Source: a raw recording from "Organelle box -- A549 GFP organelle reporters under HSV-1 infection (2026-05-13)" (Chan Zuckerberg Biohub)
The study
Live A549 human lung adenocarcinoma cells, each well carrying one of eight GFP-tagged organelle markers, are filmed uninfected or after adding mCherry-tagged herpes simplex virus 1 (HSV-1) at MOI 3. The collection allows organelles to be compared with and without virus.

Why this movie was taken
It is one of 15 fields from infected well C3; nine fields from well D3 are the uninfected control for this marker. Nobody chose it for what it shows. Four panels show one field: top left, GFP-COG8 (Golgi apparatus marker), maximum projection that may not span the whole cell depth; top right, label-free phase, one plane; bottom left, viral mCherry, which fills infected cells, one plane; bottom right, Hoechst (DNA), one plane. Spinning-disk confocal, 0.352 µm per pixel. There are only 8 frames, at 0, 3, 6, 9, 12, 15, 18 and 21 h after virus addition, so cells can move, divide or detach unseen between frames. Fluorescence is reduced in size, with fixed contrast and gamma 0.7; the brightest parts can saturate. Bleaching, drift and focus are uncorrected. Fields may overlap and are not independent replicates.

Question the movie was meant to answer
Do the COG8 signal, viral mCherry, nuclei and cell shape change over 21 h after virus addition, and if so, when and in which cells?

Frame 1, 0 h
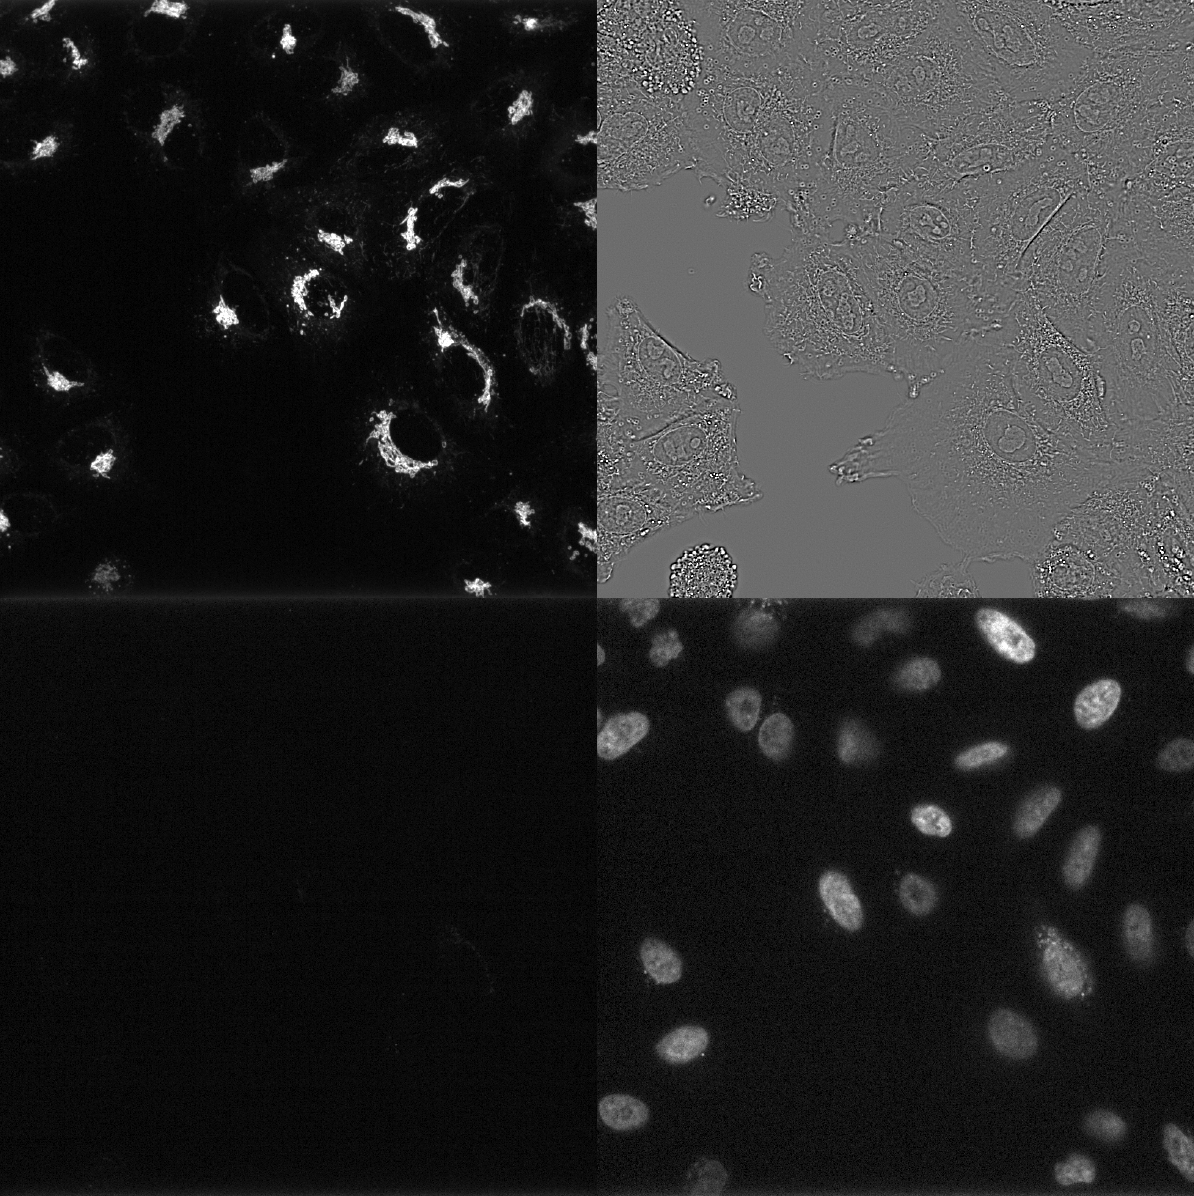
A549 cells are lung epithelial cells growing here as a patchy sheet with an open gap. Each keeps its Golgi as a ribbon of linked stacks, normally gathered beside the nucleus by microtubules and dynein. COG8 is a subunit of the COG complex, which tethers vesicles recycling enzymes between Golgi cisternae, so GFP-COG8 reports where that machinery sits. HSV-1 replicates its DNA in the nucleus, then relies on the secretory pathway to process its glycoproteins and on trans-Golgi or endosomal membranes to envelop new capsids. In other work, infection fragments the Golgi, and the movie tests whether and when that happens here.

At 0 h the cells look essentially uninfected. COG8 marks compact juxtanuclear clusters in most cells and long crescents hugging the nucleus in some larger, well-spread ones, so Golgi shape already varies. Most nuclei are smooth ovals, and phase shows nucleoli and flat cell bodies with thin lamellae at the gap. Viral mCherry is essentially absent, as expected before viral genes are expressed. One faint perinuclear arc follows a COG8 crescent in a cell that also has Hoechst-channel puncta, so it is probably autofluorescence or bleed-through. A few rounded, granular cells are already present, too early to blame on the virus.

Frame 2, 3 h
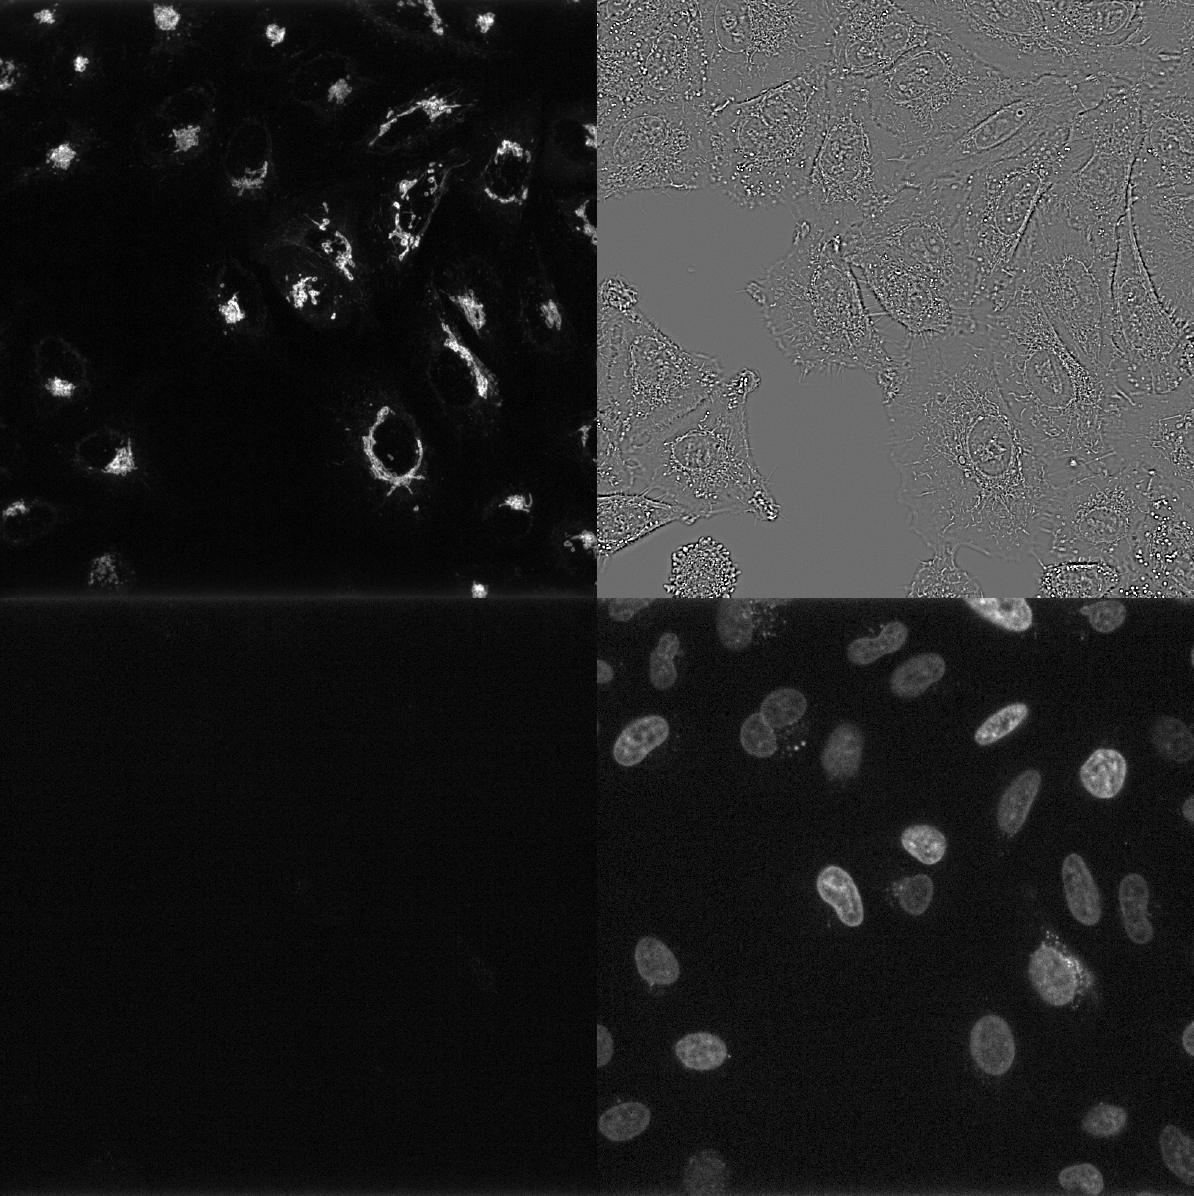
Viral reporter expression has not become detectable by 3 h: mCherry stays at background, so infected cells cannot yet be identified. In other HSV-1 infections, capsids have reached nuclei and immediate-early and early genes are active by now, so this silence does not rule out entry.

The Golgi is remodelling, but in opposite directions. In the large cell beside the gap, COG8 has extended from a crescent into an almost closed ring around the nucleus, and a cell deeper in the sheet has gone from a compact cluster to a ring. Meanwhile, a crescent near the sheet's centre has gathered into a tighter cluster with a few outlying spots. This looks more like ribbon rearrangement as cells move and change shape than uniform viral fragmentation, though an early viral effect in individual cells is possible. The large cell has also withdrawn its long process from the gap.

Nuclei remain mostly smooth. Their crisper chromatin and rims, and the clearer perinuclear Hoechst puncta, probably partly reflect focus; the puncta may be dye in lysosomes.

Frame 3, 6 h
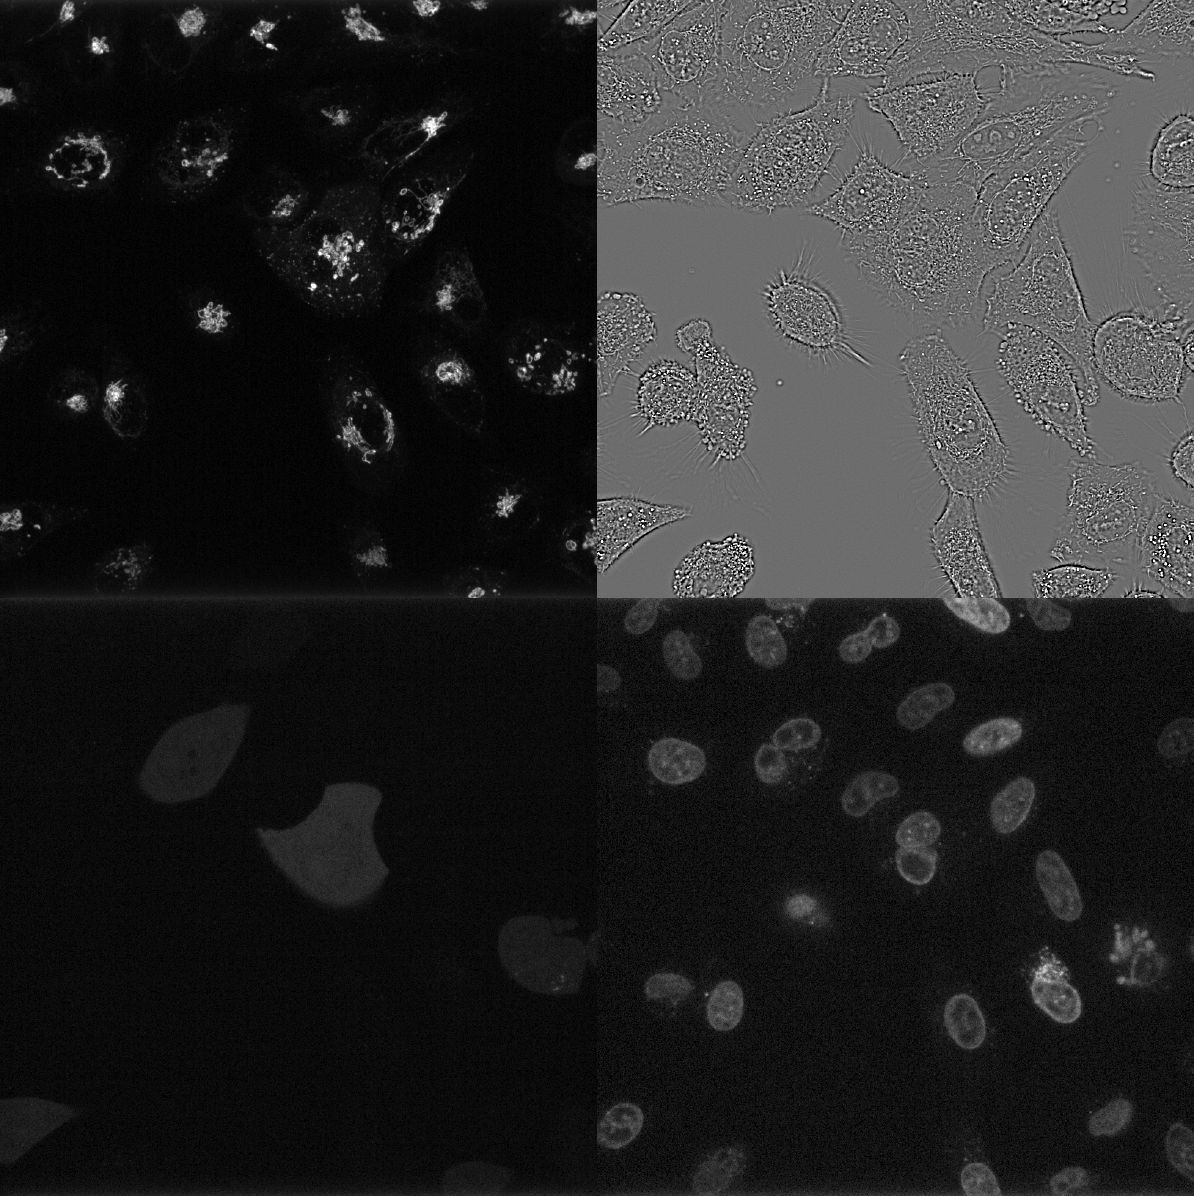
Some infected cells have now made enough viral mCherry to detect, so reporter expression crosses threshold between 3 and 6 h. A handful are clearly positive and others faint; at MOI 3, negative cells may simply lag.

Chromatin is changing in several positive cells. Two touching nuclei in one, and one of the two beneath the brightest patch, now have dim interiors and sharp Hoechst rims. Viral replication compartments probably push host chromatin outward, though focus may contribute. That patch spans two nuclei that have moved together, so fusion, an existing binucleate cell and overlap all remain possible.

COG8 has scattered from a compact cluster in one positive cell and forms separate blobs in a rounded positive cell. Yet a negative cell has gone from cluster to ring, and the large gap-edge cell's ring is breaking up while its mCherry is still at background. That cell's nucleus is already rimmed too, so it is probably infected and the reporter lags behind the cell changes.

Cells across the sheet are retracting, leaving fine fibres, and bare area rises from about 17% to 30% of the field. Negative cells contract too, including one now isolated with a compact Golgi. Uninfected fields keep closing their gaps over the same interval, so this contraction goes with exposure to virus, probably early infection below reporter detection, rather than with imaging alone.

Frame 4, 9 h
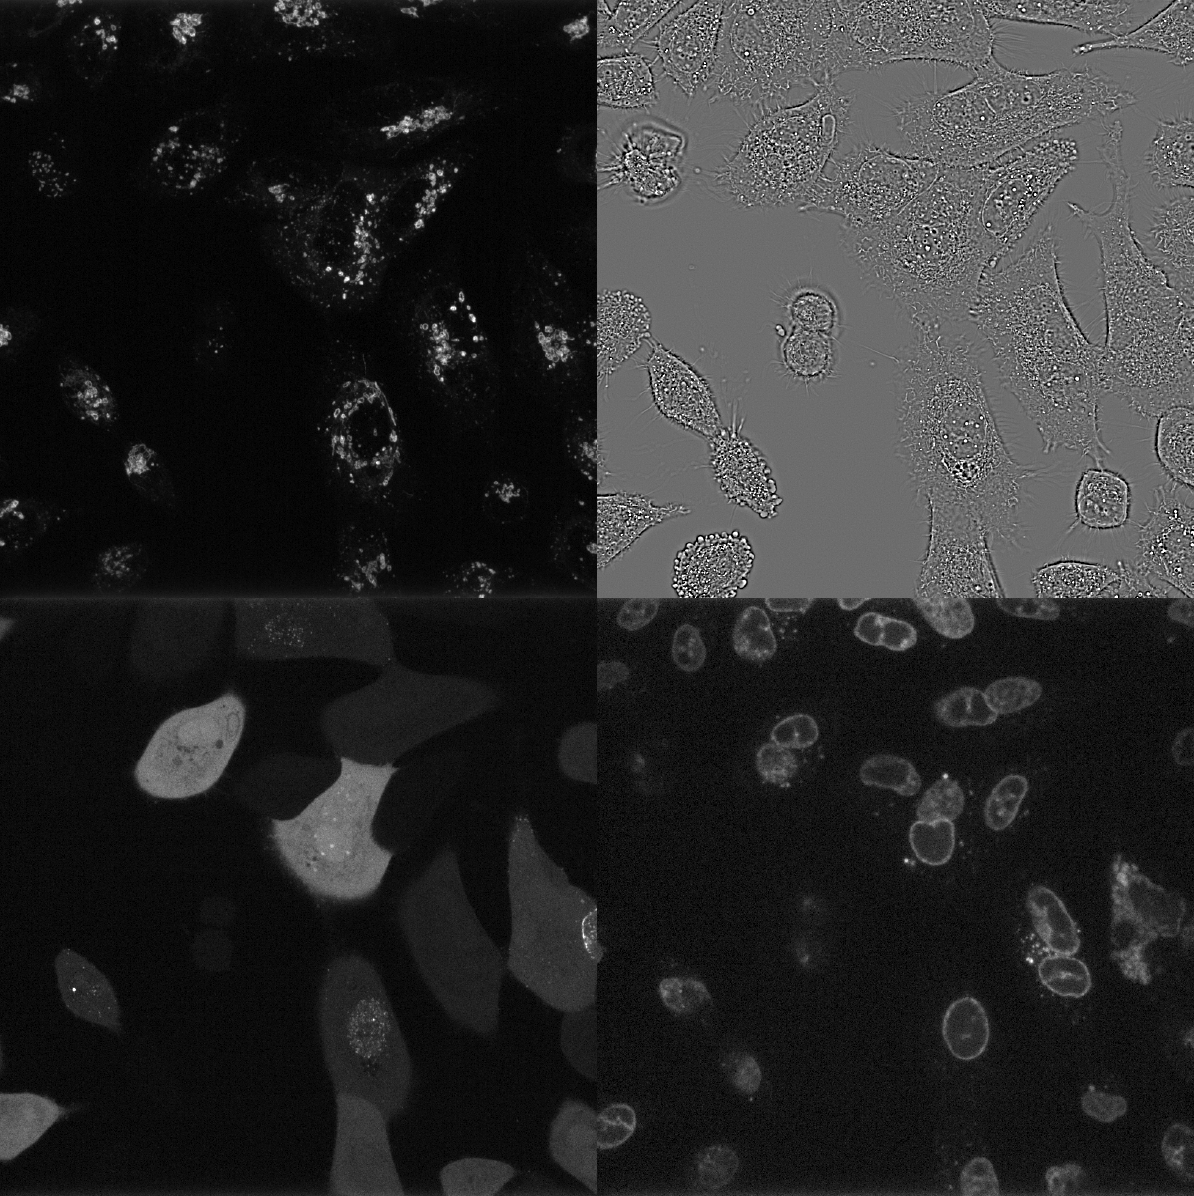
Viral gene expression is now accelerating and reaching more of the sheet. The two strongest mCherry cells have brightened four- to sixfold, and many previously negative cells are faintly positive, including the large gap-edge cell, so much of the earlier negativity was lag. Its already rimmed nucleus has enlarged from about 270 to 360 µm², and other positive nuclei keep only a strand of chromatin across the middle, supporting expanding replication compartments. Fine mCherry puncta fill the gap-edge nucleus and may mark viral assemblies there.

COG8 has broken into separate rounded pieces in several positive cells, including the gap-edge ring and the central bright patch, consistent with ribbon fragmentation and now tracking infection better.

Two pairs of formerly separate cells now appear as single mCherry-filled outlines with touching nuclei, suggesting virus-driven fusion, although overlap remains possible. The rounded positive cell has respread and regathered its COG8, so the 6 h contraction was partly reversible.

Two other cells seem to be dividing. The isolated cell is pinched into two lobes, each with its own DNA, and its COG8 has almost vanished into a few spots. The former COG8-ring cell, without detectable mCherry, has rounded and blebbed as its Golgi turned into fine, evenly scattered puncta. Mitotic cells in the uninfected well disperse COG8 in the same way, so division is more likely than death.

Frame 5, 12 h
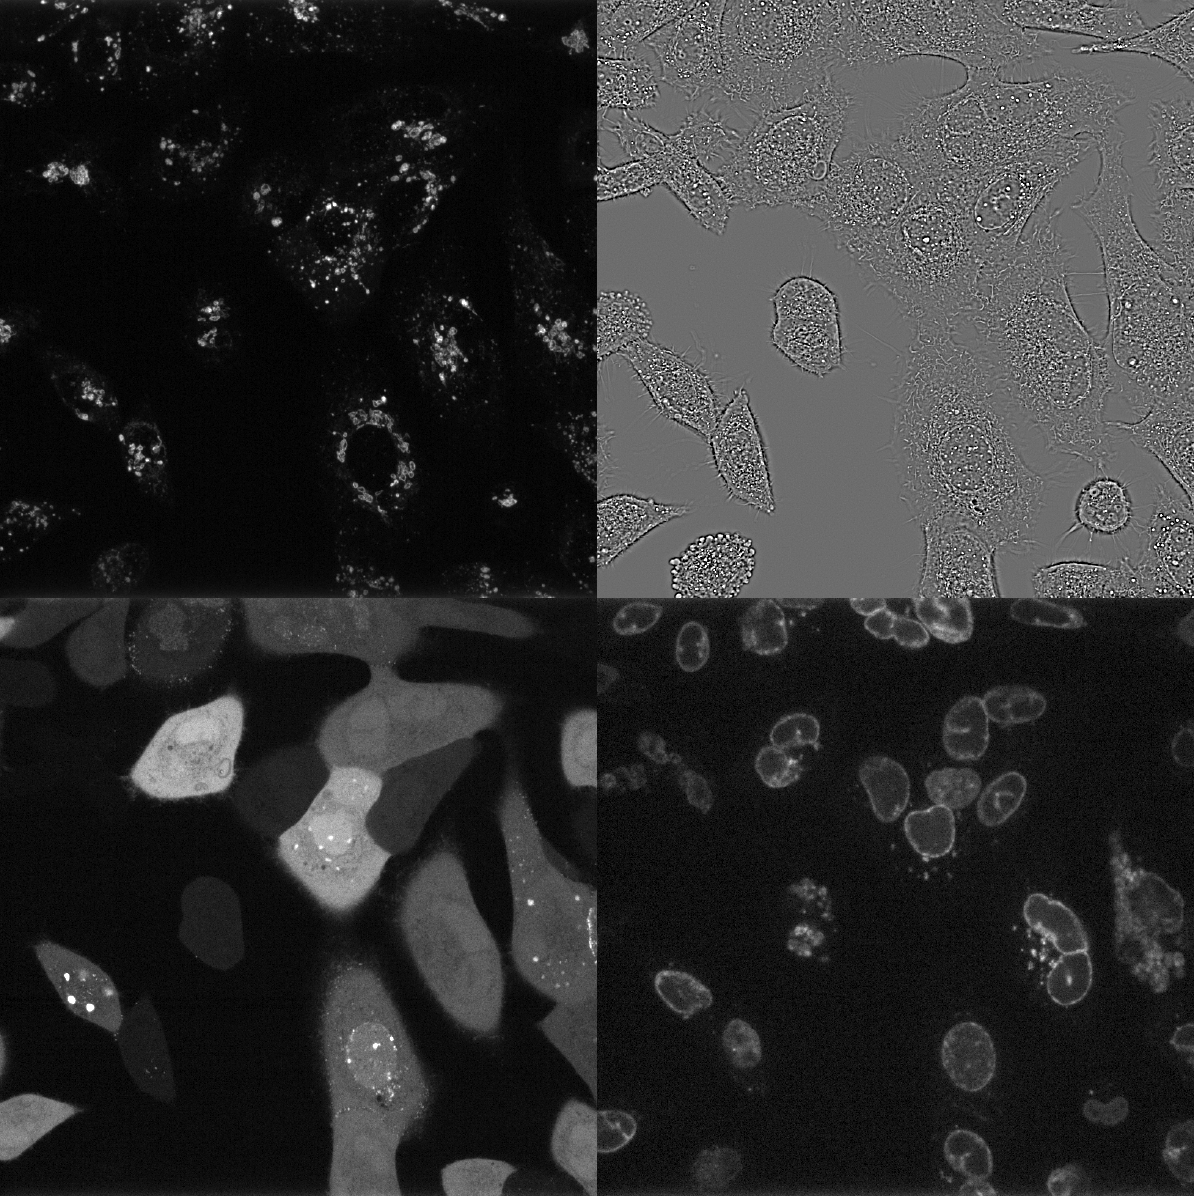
Viral expression has now spread through most of the sheet. mCherry rises clearly in cells that were faint at 9 h, and the two earliest strong cells still gain another 1.6- to 1.7-fold, so they have slowed but not stopped. The central bright cell still has sharp borders with its dim neighbours, arguing against cytoplasmic mixing there. Fine mCherry puncta have become fewer, larger foci in the gap-edge cell and big blobs in a spindle cell. About 90% of the blob area lies within the spindle cell's nuclear outline, which favours nuclear viral assemblies over lysosomal deposits; fluorescently tagged capsid protein can aggregate in nuclei in other work [PMC3432071], though the tagged protein here is not stated.

Several positive nuclei have enlarged, with dim interiors and rimmed chromatin, consistent with growing replication compartments. The gap-edge cell's COG8 now forms a ring of separate, often hollow pieces. A small cell next to the spindle cell has respread, and its compact Golgi has become blobs as mCherry appears.

Both cells that seemed to be dividing have respread abnormally. The isolated cell has flattened into one outline with two groups of DNA fragments and split COG8. The rounded, blebbed cell nearer the sheet has flattened with two adjacent COG8 clusters and several small nuclei. Both probably failed to finish division and reassembled Golgi on each side.

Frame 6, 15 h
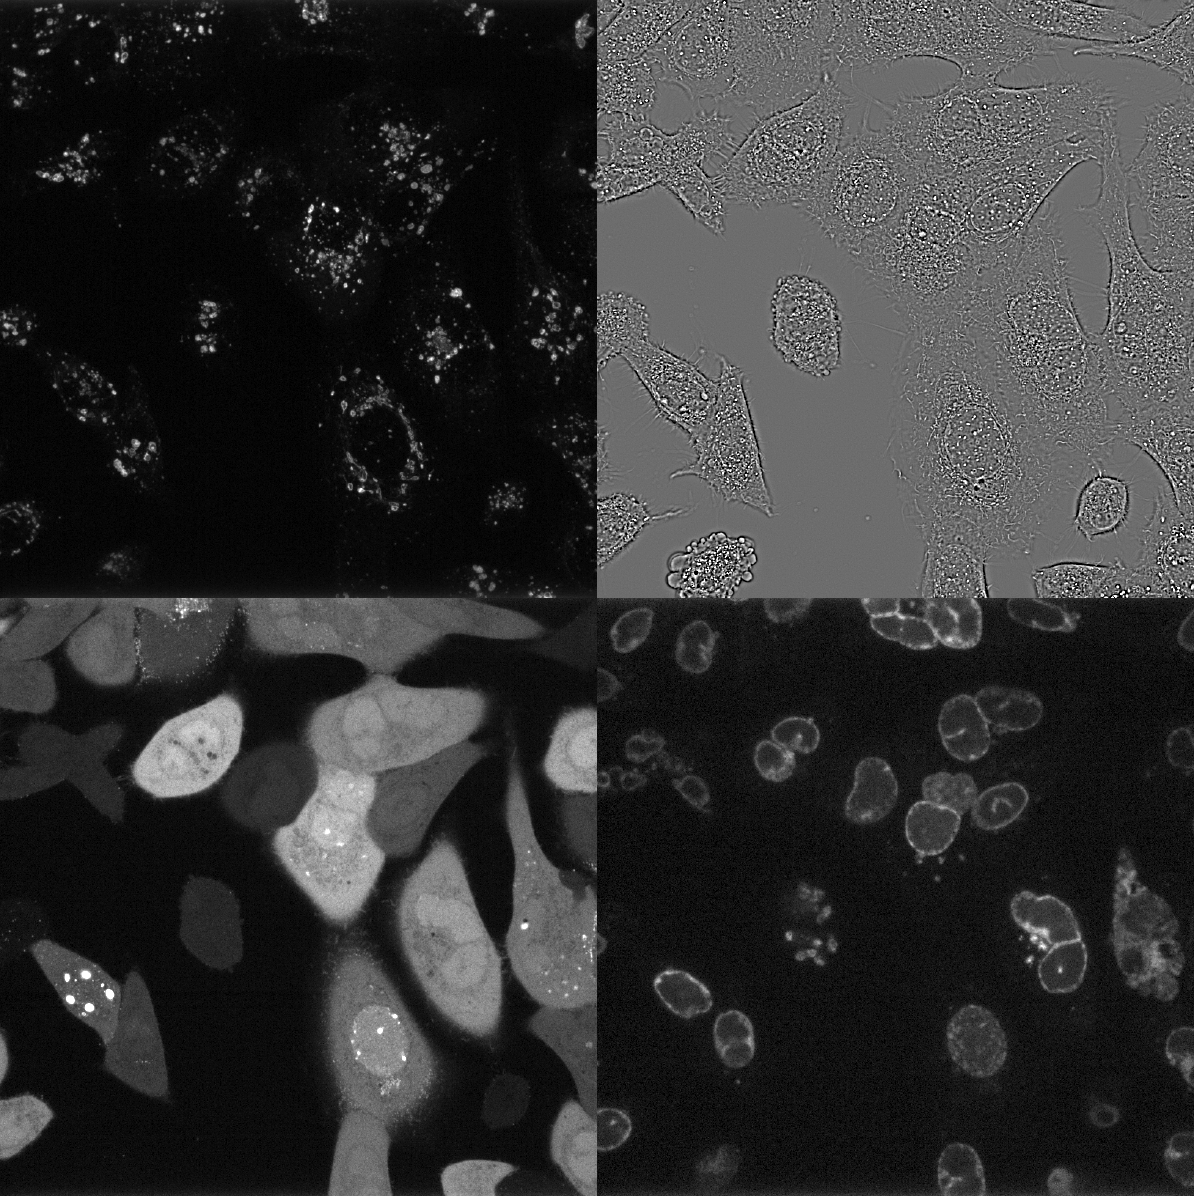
Infection is advancing in the lagging cells, and Golgi breakup accompanies it. A cell at the gap's far side and a small rounded cell both show faint mCherry as their compact COG8 clusters scatter into separate spots. The cell left with several small nuclei after its probable failed division also turns positive, and its two COG8 clusters break up. In the upper binucleate cell, COG8 disperses into many rounded pieces as mCherry rises; the gap-edge ring becomes thinner and more scattered. The pieces probably are vesiculated Golgi stacks, though COG8 leaving its membranes could contribute.

The cell beside the spindle cell spreads further, gains mCherry, and its granular nucleus clears to a chromatin rim and central band, consistent with replication compartments forming after its Golgi had already broken up. mCherry climbs strongly in the right-hand binucleate cell and now stands out in its nuclei; one nucleus has become indented.

The spindle cell's mCherry blobs grow, while puncta line a cell contact near the sheet's upper edge, perhaps viral particles or debris. An mCherry-negative cell blebs more; it was already round and granular at 0 h, so it may be stressed or dying for reasons other than the virus. Most positive cells remain attached.

